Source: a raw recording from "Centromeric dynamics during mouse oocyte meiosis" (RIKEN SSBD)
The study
The collection holds confocal time-lapses of mouse oocytes on SUMO, PIAS ligases, Sgo2 and PP2A at centromeres, and on centromeric cohesion. Rec8 is a meiotic cohesin subunit, CENP-C a kinetochore protein, and PIAS proteins are SUMO ligases.

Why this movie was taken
It is one of four recordings listed with mNeonGreen-PIAS(dn)-Rec8f(nc)-CENP-C, dominant-negative PIAS tethered to kinetochores through what is, by its name, a non-cleavable Rec8 fragment; four others carry the cleavable version. Left: fluorescence, maximum projection of 10 planes 2.6 µm apart; green is mNeonGreen on the fusion, magenta is H2B-mCherry (chromosomes). Right: transmitted light, middle plane only. Field 30 µm, 0.119 µm per pixel; 161 frames about 5.86 min apart, 0 to 937.1 min. The stage at the first frame and any treatment times are not recorded. Depth is lost in the projection. Images are smoothed, gamma 0.8, with fixed contrast per channel, so weak green may be mostly background; bleaching is uncorrected. Six frames are missing (black). Jumps of the whole field are probably re-centring.

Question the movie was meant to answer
Not stated; probably, how do the chromosomes and the tethered fusion behave over time in meiosis when the linker is non-cleavable?

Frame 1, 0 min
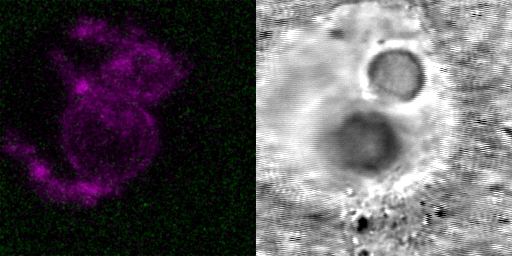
This is a fully grown mouse oocyte, apparently still in prophase I arrest with its germinal vesicle (nucleus) intact. In transmitted light the nucleus is a smooth area set against granular cytoplasm, and it holds two round, dense bodies, most likely nucleoli. H2B-mCherry shows chromatin as a thin shell around the larger nucleolus, patches over the smaller one and thicker strands nearby; no individual bivalents are condensed yet. Chromatin wrapped around a nucleolus is typical of oocytes competent to resume meiosis.

Normally, CDK1 activation breaks down the nucleus, the chromosomes condense, and a spindle aligns bivalents held together by Rec8 cohesin on their arms. At anaphase I, separase cleaves arm Rec8, while Sgo2-PP2A protects centromeric Rec8 so that sister chromatids stay paired until meiosis II.

Here CENP-C should carry dominant-negative PIAS to kinetochores, probably to disturb SUMO ligation there. With a cleavable Rec8 linker, separase could release the PIAS part; the non-cleavable linker should keep it attached through anaphase, making this a comparison for the cleavable version.

No mNeonGreen foci stand out from the speckled background, so the fusion is not yet detectable on centromeres, perhaps because little has been made.

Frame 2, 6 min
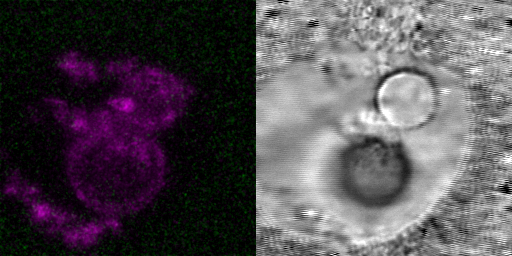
The oocyte is still held in prophase I with its nucleus intact. The nuclear edge now shows as a smooth, continuous curve against the granular cytoplasm, which supports the earlier reading of an unbroken germinal vesicle. Both nucleoli persist, so the disassembly that accompanies nuclear breakdown in other mouse oocytes has not started here. The smaller nucleolus turning from dark to bright and the sharper outlines fit a change of focal plane rather than a change in its substance.

H2B-mCherry keeps the same layout, with a shell around the larger nucleolus, strands nearby and a cap over the smaller one. A compact bright clump now stands out beside the smaller nucleolus. It may be heterochromatin turned or moved into better view, or an early sign of condensation; one frame cannot decide. Chromatin and nucleoli have shifted largely together, so this is mostly displacement of the whole nucleus or field.

The mNeonGreen fusion still forms no detectable centromeric foci.

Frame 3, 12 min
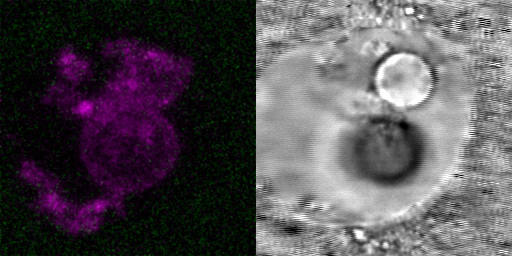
The nucleus remains intact and its contents are turning slightly, with no sign that meiosis has resumed. The smooth nuclear edge and both nucleoli persist, and the smaller nucleolus keeps its diameter of about 6.4 µm. After allowing for a shift of the whole nucleus, the larger nucleolus has moved nearly 2 µm sideways relative to the smaller one, and its chromatin shell and the neighbouring strand moved with it. This fits a small rotation of nucleoli and attached chromatin as a linked unit. In other mouse oocytes, actin-driven cytoplasmic agitation jostles the nucleus and its contents; that could be the cause here, but the frames cannot show it.

The bright clump beside the smaller nucleolus has faded. A different H2B-mCherry patch, near the upper side of the larger nucleolus, is now the brightest. This weakens the idea of early condensation: heterochromatin turning in the projection is more likely, since no individual bivalents have emerged.

The mNeonGreen fusion still forms no distinct foci.

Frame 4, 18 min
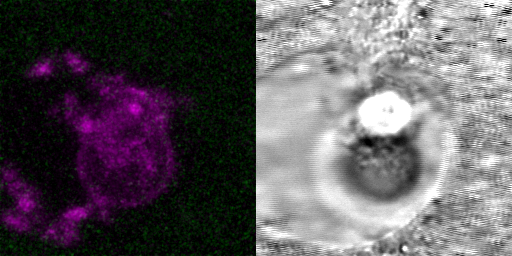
The nuclear contents are rearranging, and this is the strongest change so far, but the nucleus still looks unbroken where its edge is clear. After allowing for the whole nucleus shifting, the two nucleoli are about 2 µm closer in view, and the chromatin cap of the smaller one now overlaps the shell of the larger. The pair may be tilting in depth or truly converging. If they are converging, my earlier description of them as a rigid linked unit was too strong.

The smaller nucleolus looks smaller, with an angular outline, and the larger one is mottled on the facing side. Nucleolar disassembly precedes nuclear breakdown in mouse oocytes, so this could be its start, but defocus and overlap could look the same.

H2B-mCherry in the outlying strand has separated into clumps with a gap between them, and two discrete patches lie at the opposite end. This leaves early condensation open, though no bivalents are resolved. The mNeonGreen fusion still shows no foci.

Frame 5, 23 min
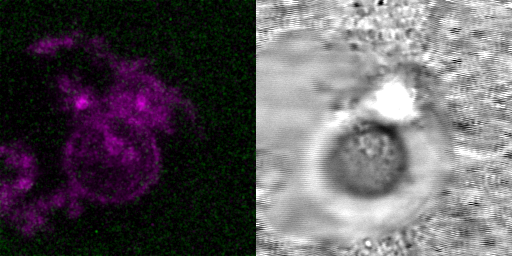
The oocyte is still in prophase I with a nucleus, but the smaller nucleolus is probably beginning to dissolve. It measured about 6.4 µm across until 12 min, about 6.3 by 4.7 µm at 18 min, and is now about 5.1 by 4.3 µm, angular, with its chromatin cap drawn in around it. Shrinkage in two successive frames is harder to explain by tilt or defocus alone. Nucleolar disassembly comes before nuclear breakdown in mouse oocytes, so this may be an early sign of meiotic resumption.

The nuclear contents are also rocking. The two nucleoli are nearly 2 µm farther apart in view than at 18 min, undoing most of their approach, so true convergence now looks unlikely; a back-and-forth tilt in depth fits better.

The larger nucleolus is again round and well defined inside a thin H2B-mCherry shell. Its mottled area coincides with an H2B-mCherry strand crossing its face, so the mottling is probably overlying chromatin.

Two compact bright spots, probably heterochromatin, carry no mNeonGreen foci, and no bivalents are resolved. The nuclear edge is fainter, but cytoplasmic granules have not visibly invaded.

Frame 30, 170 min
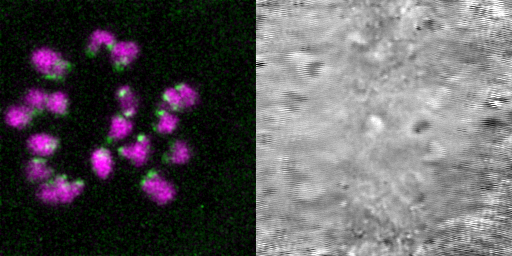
The oocyte has resumed meiosis and is now probably in prometaphase I. The nucleus broke down at about 29-41 min: at 29 min both nucleoli were collapsing and the nuclear edge was ragged, and by 41 min edge and nucleoli were gone. H2B-mCherry condensed into a clump of bivalents over the same minutes, then loosened into about 15 separate bodies spread around a hollow centre. Mouse has 20, so some probably overlap or lie outside the imaged volume.

The mNeonGreen fusion first formed foci at 35 min and had bright ones by 47 min, strengthening to a peak near 110 min, as expected if CENP-C brings it to kinetochores. Their appearance exactly at nuclear breakdown suggests that the fusion had been made in the cytoplasm and could not reach centromeres before; a change in binding at meiotic entry could look the same.

Many peripheral bivalents turn their foci inward and their chromatin outward. This fits known mouse prometaphase, where kinetochores face a central microtubule mass, though microtubules are unlabelled here. Several bivalents carry both foci on the same side, so their homologous kinetochores are probably not yet bi-oriented; one slender central bivalent has foci at opposite ends and may be under tension.

No plate has formed and homologues have not separated, so the non-cleavable linker is not yet tested.

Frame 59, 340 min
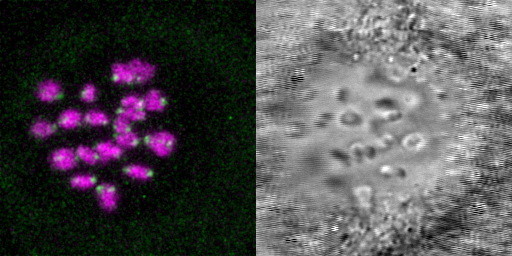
The bivalents have gathered into and filled the central region that was largely empty at 170 min, but the oocyte is still in prometaphase I. About 19-20 H2B-mCherry bodies can now be made out, close to the full mouse set of 20. This supports the earlier guess that overlap or limited depth hid some, and homologues have not separated.

A granule-free zone now surrounds them, probably the spindle, which excludes organelles; microtubules are unlabelled. Several bivalents are elongated in a shared direction, some with mNeonGreen foci at opposite ends, so they are probably bi-oriented or becoming so along that spindle axis. Others are not: one at the cluster's edge carries both foci on its inward side.

The bivalents remain scattered along the likely axis and keep shuffling by a micron or so, without a plate. Disturbed kinetochore SUMO ligation could slow alignment, but without a control this may be ordinary prometaphase. The foci look weaker, which bleaching could explain.

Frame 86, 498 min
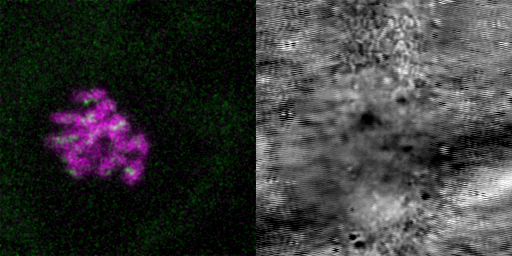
The oocyte has completed anaphase I, and one chromosome set is now loosening as meiosis II begins. The bivalents of 340 min drew into a disc-like group, either a plate seen obliquely or one still incompletely aligned. At 410 min they stretched along one shared direction; by 416 min they had split into two sets about 13 µm apart, and by 422 min about 16 µm. The two sets carry roughly equal H2B-mCherry, and no chromosome is plainly stranded between them at 422 min, so separase has cut arm cohesion and the homologues have parted despite the tethered PIAS fragment.

One set then left the imaged field. The other packed into a dome about 10 µm wide at 474 min, with many mNeonGreen foci along its convex rim, as expected if kinetochores led it towards a pole. By 498 min the dome had opened into short, rod-like chromosomes, probably as a meiosis II spindle began to form around them. The broad dark and bright bands in transmitted light after anaphase might be the cell edge or a polar body boundary, but this is uncertain.

Both sets kept fusion foci, with no drop in brightness through anaphase. This fits a linker that separase cannot cut, but it does not prove it: in one recording of the cleavable version, foci also persist on the compact set after anaphase I.

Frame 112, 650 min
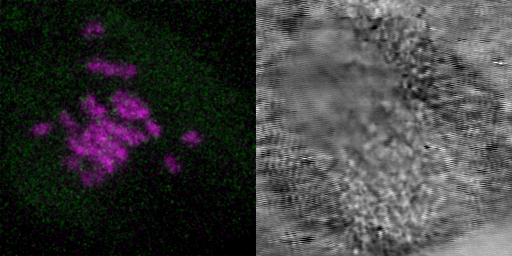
The oocyte is in meiosis II with chromosomes scattered along the likely spindle, and the scattered bodies are probably single chromatids released by early loss of sister cohesion. Up to about 545 min the chromosomes standing apart were mostly rods about 3.4 by 2.4 µm with about half the H2B-mCherry of a meiosis I bivalent, as expected for intact sister pairs. From 568 min nearly all the isolated bodies are smaller, about 2.4 by 1.9 µm, and hold about a quarter of a bivalent's H2B-mCherry. Up to seven are resolved at once, on both sides of the cluster and as far as 15 µm from its centre. The signal of the whole set barely changed meanwhile, so bleaching does not explain the halving, although small whole chromosomes could account for a few.

A single chromatid cannot balance opposing pulls and drifts towards either pole. In other mouse eggs, degrading REC8 releases chromatids that scatter over the spindle in this way [PMC12618256]. Kinetochore-tethered dominant-negative PIAS could weaken sister cohesion here, but this movie alone cannot show the cause.

The chromatids shift between frames, while most H2B-mCherry stays in an irregular cluster across the middle of a granule-free, oblique zone, likely the spindle.

The fusion's foci faded mainly between 504 and 545 min, as the compact set opened, and are now barely above background.

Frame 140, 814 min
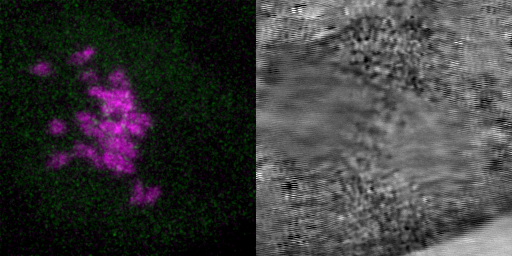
The oocyte appears to be holding in a meiosis II, metaphase-like state, with a plate that gathers most chromosomes but is not yet complete. The likely spindle is clearer than at 650 min: two smooth, granule-poor halves flank the chromatin, and most H2B-mCherry now forms an irregular band about 11-13 µm long across their middle. Several small bodies remain outside it, mostly 8-13 µm from its centre. A small group on one side at 791 min had moved in or merged with the band by 808 min, while others stayed out on the opposite side.

Most of these bodies still hold about a quarter to a third of a bivalent's H2B-mCherry, which supports single chromatids rather than misaligned sister pairs, though the whole set has also brightened and a few larger ones could be intact pairs or two bodies touching. Chromatids that attach to one pole at a time would wander in and out of the plate as seen here. No anaphase is seen; mouse eggs normally arrest at metaphase II through Emi2, so the delay need not come from the fusion.

The fusion's foci stay close to the background of the cytoplasm throughout, so whether any remains at kinetochores cannot be judged.

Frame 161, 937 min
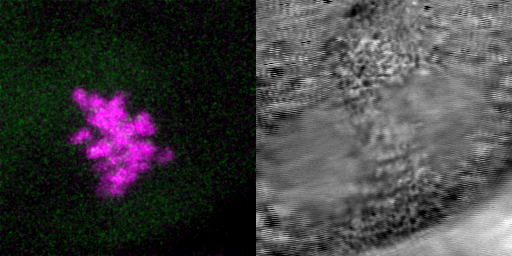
The oocyte is still in a metaphase II-like state, and its plate looks most complete now, but gathering has not been one-way. At 867 min one small body stood clearly apart; by 884-890 min several lay off the plate on both sides, up to about 13 µm from its centre. At 914-920 min a few still lay off it, and over the next 17 min most moved in or merged, leaving about two within a couple of microns of an irregular band some 13 µm long. This moment may therefore be one tight phase of continuing movement. The off-plate bodies kept the small size and low H2B-mCherry of single chromatids, which can swing between poles and also pass through the plate, so a neater plate does not mean sister cohesion was restored.

From 914 to 931 min, H2B-mCherry also marked a curved mass and a compact body at or beyond the oocyte edge, most likely the chromatin of the first polar body, which received the other set at anaphase I. Their absence at 937 min, when the plate abruptly brightens, fits a focal shift.

The smooth spindle halves remain, without anaphase II. The fusion leaves only faint spots on the plate, close to background, so its retention stays unresolved.

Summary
Meiosis I separates homologous chromosomes when separase cuts arm cohesin, while protected centromeric cohesin keeps sisters paired for meiosis II. Here CENP-C was expected to hold dominant-negative PIAS at kinetochores through an uncleavable linker. The oocyte began in prophase I; its smaller nucleolus shrank at 18-23 min and the nucleus broke down at about 29-41 min. Fusion foci first appeared at 35 min. By 170 min about 15 separate bodies, mostly bivalents, carried clear foci, many facing inward. By 340 min bivalents had filled the centre, some apparently bi-oriented. Anaphase I is seen directly: bivalents stretched at 410 min, and two sets stood about 13 µm apart at 416 min and 16 µm at 422 min. One set compacted, still with foci, and opened from about 498 min. From 568 min small bodies, probably single chromatids, scattered along a probable meiosis II spindle. They moved in and out of an irregular plate, which was most complete at 937 min, without a visible second anaphase.

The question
The movie answers this partly. The fusion marked kinetochores from nuclear breakdown and stayed on both sets through anaphase I with no drop in brightness, as an uncut linker predicts. However, in one cleavable recording foci also persist on the set after anaphase I, so retention cannot be credited to the linker. Homologues separated, and polar body chromatin appeared at 914-931 min. In meiosis II the stragglers held about a quarter of a bivalent's H2B-mCherry, against about half for the chromosomes standing apart at 515-545 min, so sisters had probably separated early. A second non-cleavable recording also scatters small bodies, while a third mostly aligns; the stragglers of the one cleavable oocyte that could be followed are about half a bivalent, like whole sister pairs. This fits weakened centromeric cohesion, but with so few oocytes and no untethered control the movies cannot attribute it to PIAS.

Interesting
1. Isolated chromosomes fell to about half their H2B-mCherry between 545 and 568 min, while the whole set barely changed. Sisters may part as the meiosis II spindle begins to pull, rather than at anaphase I itself. That the bodies are single chromatids is fairly certain; the time is less so, because crowded chromosomes hide earlier splits. Finer z-stacks with a centromere marker, and chromosome spreads at 500 and 570 min, would test it.

2. Fusion foci survived anaphase I but faded to near background between about 504 and 545 min, as the compact set opened, faster than bleaching had dimmed them before. Foci in the cleavable recording fade at the same step. The fusion may leave kinetochores on entering meiosis II, or uncrowding may spread a weak signal. Confidence is moderate for the timing and low for the cause. Photobleaching recovery and fixed kinetochore staining would separate these.

3. Foci appeared within about 6 min of nuclear breakdown, with none before. The fusion may be kept out of the nucleus until its envelope opens, so its effect on SUMO ligation would begin only then. The timing is certain; exclusion is a guess, since bound protein could also be made later. Imaging the fusion's nuclear and cytoplasmic levels at higher gain before breakdown would test it.

